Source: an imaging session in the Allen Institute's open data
# One grating, many images: how a moving eye reshapes a repeated stimulus in two visual areas

A mouse was shown the same drifting grating more than two thousand times. The point of such repetition is to make a stimulus perfectly predictable. But this mouse ran almost without pause, and while it ran its eye jumped about once every five seconds. Each jump changed where the stripes fell on the retina, and many cells in primary visual cortex (V1) followed the retina faithfully. When gaze differed by 11 degrees, the identical grating made V1 cells rise and fall at quite different moments. Cells in the next visual area, the lateromedial area (LM), kept much of their timing, although gaze changed the strength of responses in both areas.

Deep cells stood out in both areas. About 320 µm down, more than a fifth became active when the screen stayed blank, and running excited far more cells than near the surface.

## The circuit and the experiment

From other work, signals from the eye pass through the thalamus and enter V1 mainly in layer 4. They spread to layers 2 and 3 above and to layers 5 and 6 below, which send output to other regions. LM receives much of its input from V1 and projects back to it.

This session followed 1,989 neurons for 73 minutes in one female mouse, four and a half months old, with its head fixed above a running disc. It had no task. Of the cells, 1,143 lay in V1 and 846 in LM, at depths near 60, 200, 320 and 395 µm in each area. They carried a fast calcium indicator, jGCaMP8s, tethered inside the cell body, so little signal came from surrounding fibres. Excitatory and inhibitory neurons were both labelled and cannot be told apart. Cell bodies were smallest and most crowded near 200 µm and larger below. A reasonable guess is that the 200 µm cells lay in or near layer 4 and the 320 µm cells in layer 5, but no anatomy confirms this.

The repeated grating, called the standard, had vertical bars and appeared for 0.37 s every 0.7 s. It was shown 2,134 times. Four rare events replaced it 35 times each: a grating turned by 45 degrees, one turned by 90 degrees, a motionless grating, and an omission. Before and after came the same shuffled sequence, in which 14 drift directions, the motionless grating and a blank were equally common. Rapid and irregularly timed sequences, a continuously displayed moving grating, a texture film and small mapping patches followed.

Tuned cells began responding within about 0.1 s, 63% of cells distinguished grating directions, and 70% responded repeatably to the film. The standard drew about 30% less activity than the same grating did when shuffled.

## Gaze sets when V1 cells fire

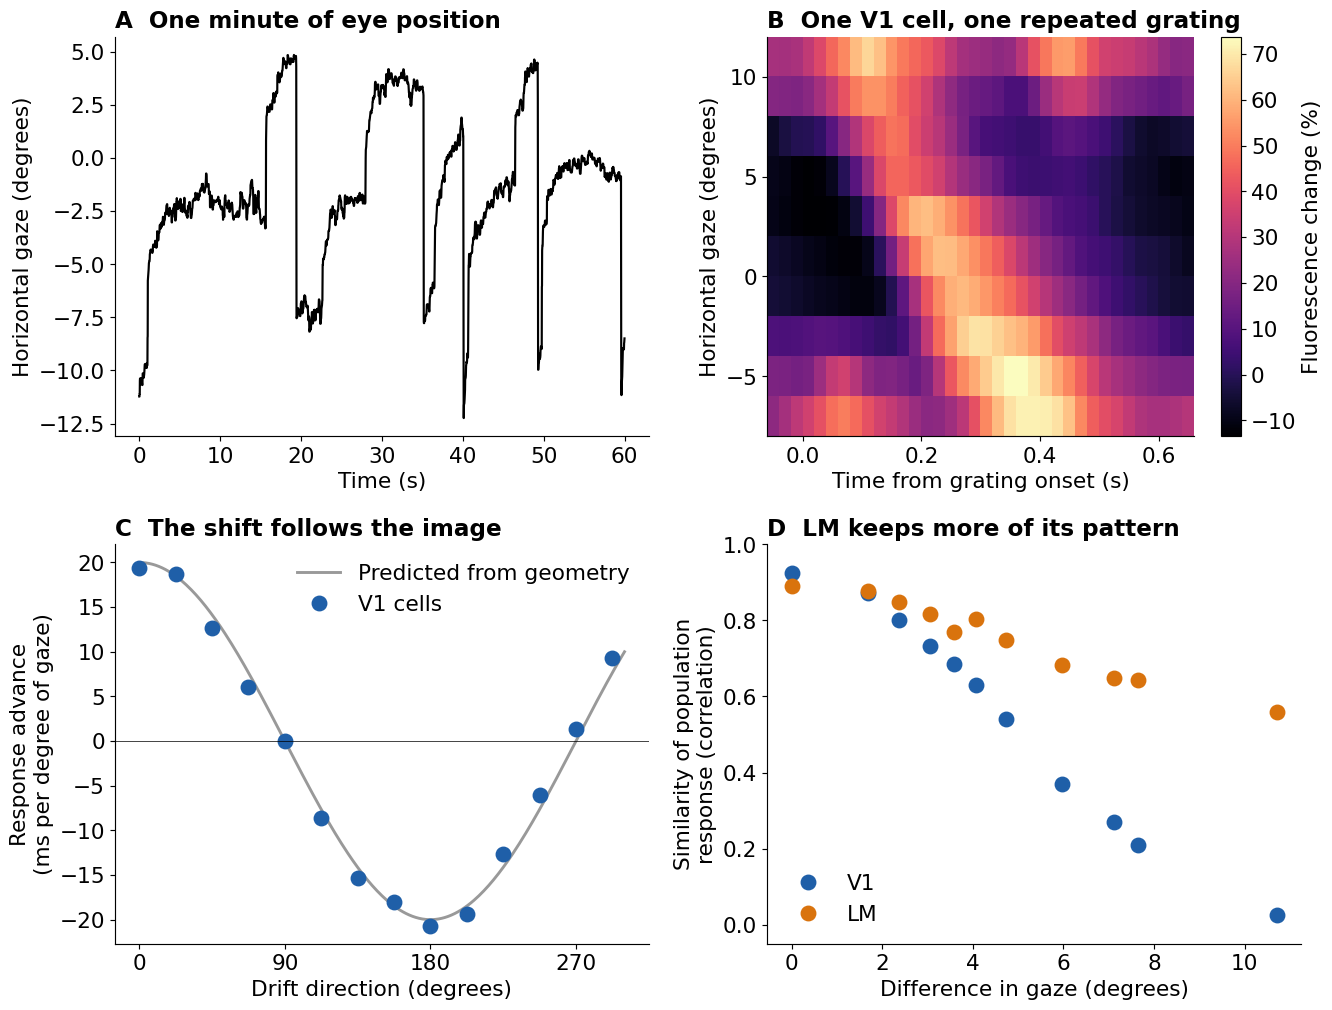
The eye made 715 saccades, or rapid jumps, with a typical size of about 9 degrees (panel A). They came at 11.6 per minute during running and less than one per minute at rest. The grating always started at the same place on the screen, so the direction of gaze decided when a bright or dark bar would reach a given spot on the retina.

The V1 cell in panel B, a particularly clear case, peaked near 0.1 s at one extreme of gaze and near 0.4 s at the other. Among 263 V1 cells that clearly followed the passing bars, 98% shifted their timing in the same direction, and most by nearly the same amount. The bars moved at 50 degrees per second, so one degree of gaze should be worth 20 ms. That relation supplies the degree scale used here, since the eye camera was not separately calibrated.

The shuffled gratings give an independent test. If the image on the retina causes the shift, it should reverse when the bars drift the opposite way. It should vanish for horizontal bars, which a sideways eye movement merely slides along their length. Both happened. Across all 14 directions the shifts followed the predicted cosine with a correlation of 0.996 (panel C). Arousal or movement of the brain would not produce this dependence on the direction of the bars.

Gaze accounted for about as much of V1's activity as the average response to the grating did. On held-out trials, time within the grating cycle explained 3.4% of a V1 cell's moment-to-moment signal on average, and adding gaze raised this to 6.7%. Gaze explained at least one extra percentage point in 46% of V1 cells. Running speed did so in 9% and pupil size in 3%, though the mouse rarely stopped.

The likely mechanism is the classical simple cell, whose receptive field has separate zones for light and dark and which fires when the bars line up with them. Some of what would pass for unreliable responses to a fixed stimulus was reliable responding to a displaced one.

## LM keeps more of its timing when the eye moves

A population's timing pattern describes when each cell rises and falls around its own average. For separate sets of trials with the same gaze, this pattern was highly repeatable in both areas, with correlations of 0.92 in V1 and 0.89 in LM. With gaze 11 degrees apart, a little under half a stripe cycle, the correlation fell to 0.03 in V1 but only to 0.56 in LM (panel D).

The difference held at every depth. V1 values ranged from −0.10 to 0.29, and LM values from 0.43 to 0.88. In both areas the cells near 200 µm were the most disrupted. A few bright cells were not responsible: with all clearly responding cells weighted equally, the values were 0.15 in V1 and 0.45 in LM.

LM cells probably pool inputs from V1 cells with differently placed light and dark zones. Pooling would tie their timing more to the grating's appearance than to the exact position of its bars. One caution is that the two recorded patches viewed different parts of the screen.

LM's advantage lay in timing, however. Which cells fired most over the whole grating changed about equally in the two areas, with correlations near 0.5 in each across the same 11 degrees. Eye position on single held-out trials could also be read from LM as accurately as from V1, with a correlation of about 0.9 in each.

## Saccades reach the cortex even on a grey screen

Some cells responded to the eye movement itself. For 143 saccades made in the brief grey gaps between gratings, 12% of cells were excited within 0.2 s, and 12% distinguished the two directions of movement. About 1% would pass each test by chance. Of the cells with a direction preference on grey, 90% leaned the same way when saccades crossed a grating.

The uppermost cells were largely left out. Only 2% of them were excited, against 11–19% at the other depths. Direction preference was most common in LM near 320 µm, where 29% of cells showed it.

Miura and Scanziani (2022) showed that mouse V1 receives a direction-specific, non-visual saccade signal from the pulvinar, a higher nucleus of the thalamus. The same input is a plausible source here. The edges of the monitor also swept across the retina, and the last grating's trace was still fading, so this session cannot establish that the signal was non-visual.

## Deep cells fill the gaps between gratings

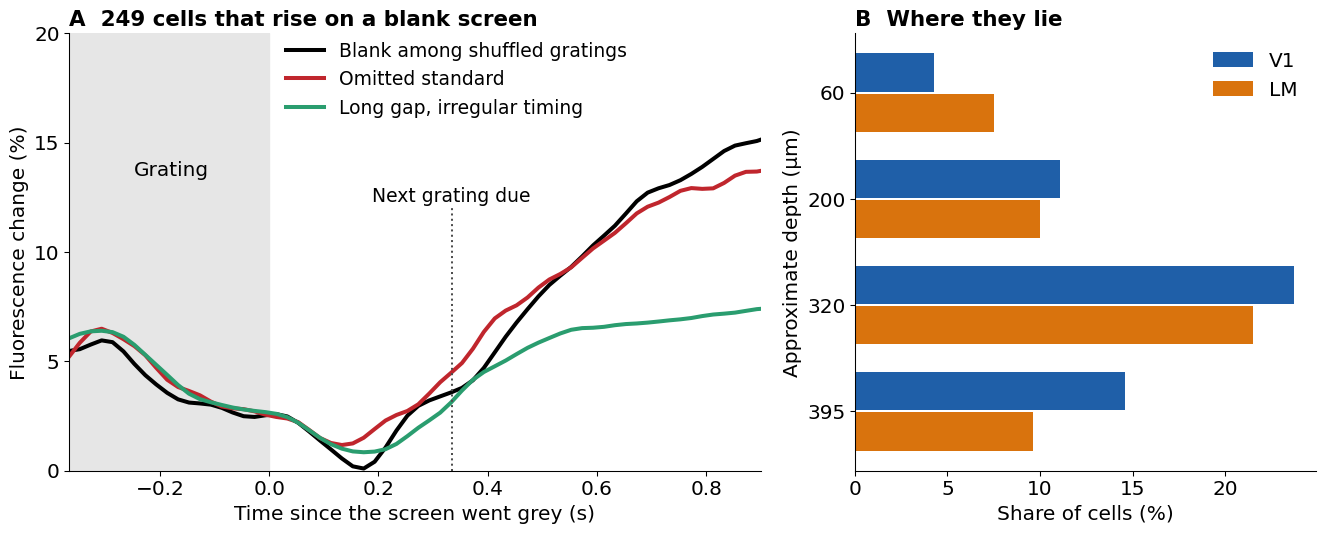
One cell in eight, 249 in all, was more active during a blank than during the average grating. For 170 of them the blank beat every grating shown. These cells were found most often near 320 µm, where they made up 24% of V1 cells and 22% of LM cells. Near the surface they made up 4% and 8% (panel B). Signal quality was similar at the surface and at 320 µm in V1, so visibility is unlikely to explain that difference. It may explain the drop at 395 µm, where signals were faintest: among cells with adequate signals, about a quarter rose at both lower depths.

Their average fluorescence fell during a grating and reached its lowest point about 0.15 s after the grating ended. It then climbed for most of a second (panel A). The next grating normally cut the climb short, so an omission looked like a large, special response. The rise was about 15 times larger in the cell bodies than in the tissue around them, and it was as large after horizontal bars as after vertical ones. That argues against both stray fluorescence and an afterimage of particular stripes.

Several things suggest that these cells were recovering from suppression and not reporting a broken prediction. The climb began before the next grating was due. It began at about the same delay, 0.2–0.3 s after the screen went grey, under regular, irregular and rapid rhythms. And omitting the endlessly repeated standard did about as much as inserting a blank among shuffled gratings, with fluorescence rises of 10.5% and 12.1%. Cells picked independently, from the irregular sequence, favoured the omission modestly, at 10.0% against 8.4%.

One result resists the simplest version of this account. When timing was irregular and long gaps were common, the same 249 cells rose only about half as far, by 5.7%. The choice of cells explains part of this. Those picked from the irregular sequence rose nearly as far in its gaps as after an omission, although their firing still faded sooner. The cells may adapt to frequent blanks, and the irregular sequence also came later in the session. But a shuffled blank breaks the rhythm just as an omission does, so a contribution from expected timing remains possible.

Other studies have found that visual cortical firing ramps straight through an omitted image (Nitzan and Buzsáki, 2025), and that such ramps reflect relaxation from the previous stimulus (Huang and colleagues, 2026). Here the rising cells were most common in the probable output layers. A plausible mechanism is that full-screen gratings recruit broad inhibition, which releases these otherwise active cells as it fades.

## Rare orientations are amplified least at mid-depth

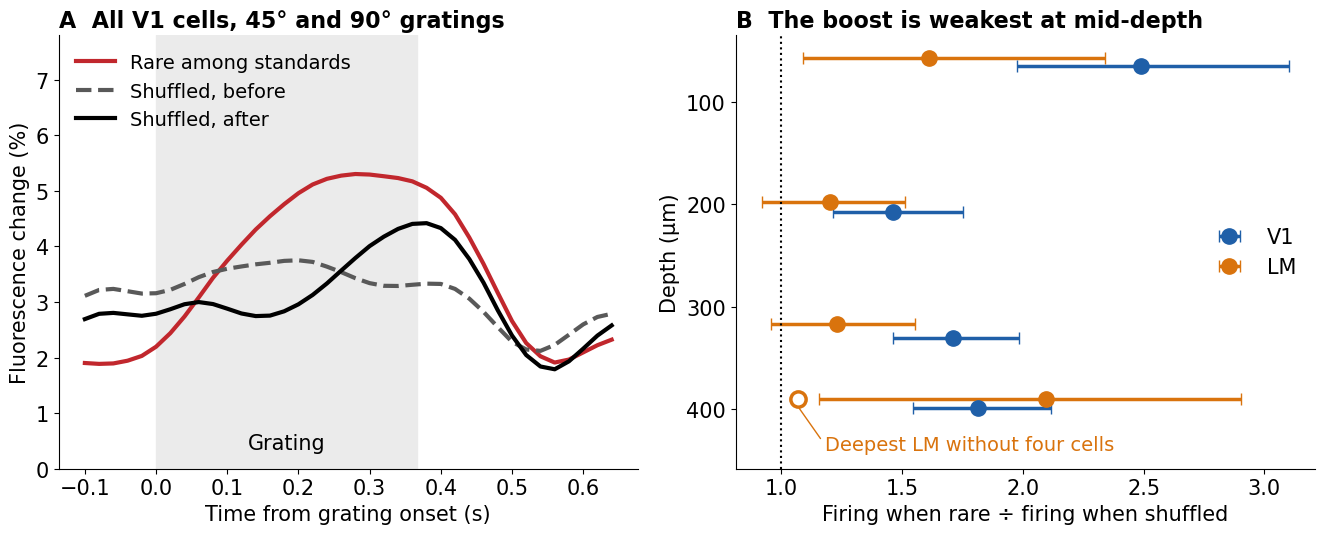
A turned grating among standards drove 1.8 times as much inferred firing in V1 as the same grating did when shuffled. In LM the factor was 1.4. Measured as fluorescence, the factors were smaller, about 1.4 and 1.1. The extra V1 activity appeared by about 0.1 s and exceeded the shuffled responses recorded both before and afterwards (panel A). Most of it remained after allowing for running, pupil size, gaze and elapsed time.

The amplification varied with depth (panel B, with 95% intervals over cells and trials). From top to bottom, V1 showed factors of 2.5, 1.5, 1.7 and 1.8. LM showed 1.6, 1.2, 1.2 and 2.1, but its profile is less secure. Its small mid-depth effect was absent from the average fluorescence. At its greatest depth, four of 146 cells supplied nearly all the extra firing, and without them the factor was 1.1. Earlier electrical recordings placed this kind of enhancement in V1's upper layers (Gallimore, Ricci and Hamm, 2023). The uppermost V1 cells here agree, but deep V1 cells were also clearly affected.

The cells involved were mostly selective for what appeared. Of 160 cells clearly enhanced for a turned grating, only 26 were enhanced for both angles, and only a handful of those also for a motionless grating or an omission. Thirty cells were clearly reduced. The motionless grating was just as rare but shared the standard's orientation, and it gained only about 9%.

The simplest explanation is that cells tuned to other orientations rest during the standards and then respond at full strength. Consistent with this, V1's response to a rare grating grew with the time since a similar one had appeared. Against it, responses in the shuffled sequences showed no recovery over gaps of up to five seconds. Either recovery is slower than that, or the circuit adds amplification of its own. If the 200 µm cells do lie in layer 4, their weak effect suggests that much of the boost arises beyond the input layer.

## Running mainly recruits the deeper cells

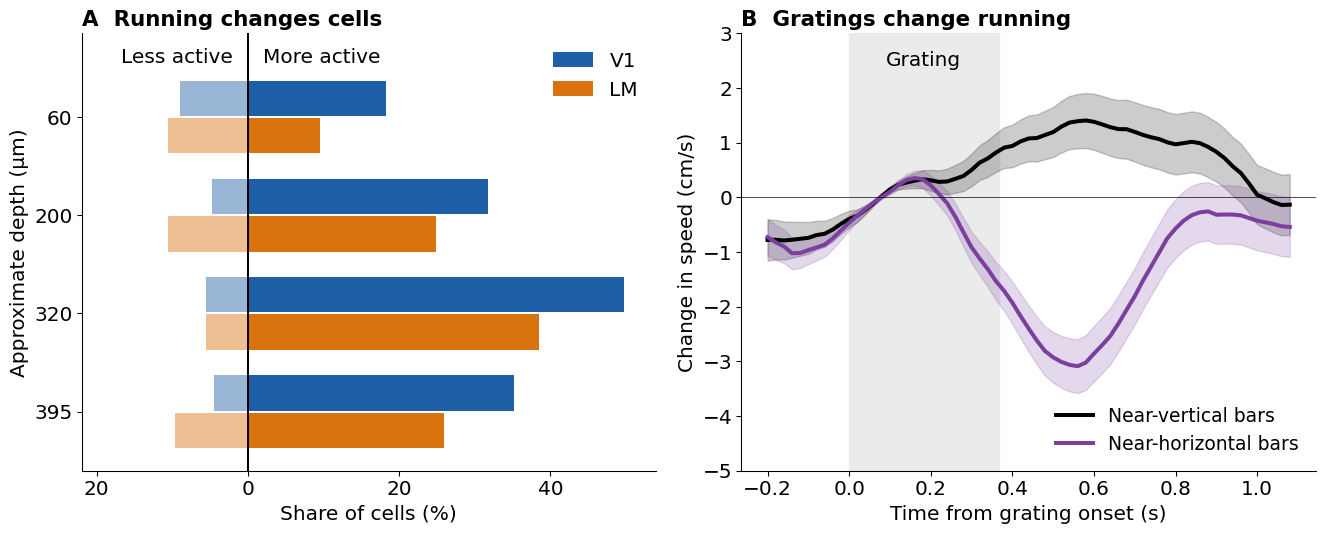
The mouse ran for 97% of the first 48 minutes, averaging 26 cm/s, so the main experiment describes cortex during locomotion. Only later did it alternate between running and rest. In that period running raised inferred firing in 30% of cells, typically doubling it. It lowered firing in 7%, typically to less than half.

Excitation was detected most often near 320 µm, in 50% of V1 cells and 39% of LM cells. Near the surface the shares were 18% and 10% (panel A). Total firing rose as much at 395 as at 320 µm, about 1.5-fold. Cells that rose on a blank screen were excited more often than the rest, 46% against 27%, but so were other equally active cells, at 41%. The balance of excitation and suppression is less certain than the depth profile. Discounting a slow brightness change shared by all cells gave 22% excited and 21% suppressed, with excitation still most common near 320 µm.

A cell's response to running was only partly a fixed trait. Across four kinds of visual display, the cell-by-cell effects correlated at 0.22–0.42, against a repeatability of 0.5–0.8 within one display. This fits the known picture in which locomotion acts through neuromodulators and local inhibitory cells, with an outcome that depends on the visual input. The pupil widened whenever the mouse ran, so movement and arousal cannot be separated here.

## Horizontal bars act as a brake

The influence also ran from the screen to the legs. Near-horizontal bars, drifting up or down, slowed the mouse by 2.8 cm/s, about a tenth of its speed. After near-vertical bars it gained 1.2 cm/s, much as it did after a blank. The two courses separated about 0.3 s after the grating appeared and rejoined by about one second (panel B, with standard errors).

The difference appeared in both shuffled sequences, half an hour apart. It appeared again, at half the size, in the rapid sequence, which had a different order. The rare horizontal grating slowed the mouse by a similar 3.1 cm/s. That slowing could easily be mistaken for surprise, yet the orientation alone was enough to cause it.

One guess is that vertical motion of the whole scene signals a loss of balance and triggers a postural reflex. Such a reflex could run through the brainstem without involving the recorded cells.

## A blank screen leaves the cortex busy, and few cells are clearly unresponsive

The session had no long period without stimuli, but the later parts of the grey gaps added up to 137 s. Average inferred firing in such gaps was about as high as during the gratings around them. What changed was its location. LM cells near 320 µm were about 1.2 times as active on grey as during gratings, reaching 1.7 times among the standards, while those near 200 µm fell to about 0.7 times.

Activity on grey kept a faint imprint of visual tuning. Pairs of V1 cells with similar direction preferences had a mean correlation of 0.011, against 0.003 for dissimilar pairs, and LM was nearly the same. These values are tiny, but the difference exceeded chance and excluded close neighbours that might share light. Shared inputs or connections between similarly tuned cells would explain this, although gaps this brief may also hold echoes of the last stimulus.

Only 234 cells, 12%, showed no selective response to gratings, film or mapping patches, and more sensitive measures nearly halved that share. They were rare in the middle depths of V1, at 2%, and common in the uppermost and deepest parts of LM, at 30% and 34%. Three quarters of them were among the quarter of cells with the weakest signals. Among the half of all cells with the clearest signals, just 13 responded to nothing shown. Running still changed 29% of the unresponsive group, so at least some were working neurons. For most, the silence probably reflects sparse firing or a faint signal.

## How far this reaches

These measurements come from one mouse, with one patch of tissue at each depth in each area. Focus drifted by 8–14 µm and average gaze also moved over the session, so slow changes in response size cannot be read as learning. The best-supported result is the dependence on gaze, which matched a geometric prediction on separate trials. It implies that any circuit learning to expect this standard had to do so from a V1 pattern that changed every few seconds. Whether the steadier timing in LM provides the basis for such an expectation is an open question.

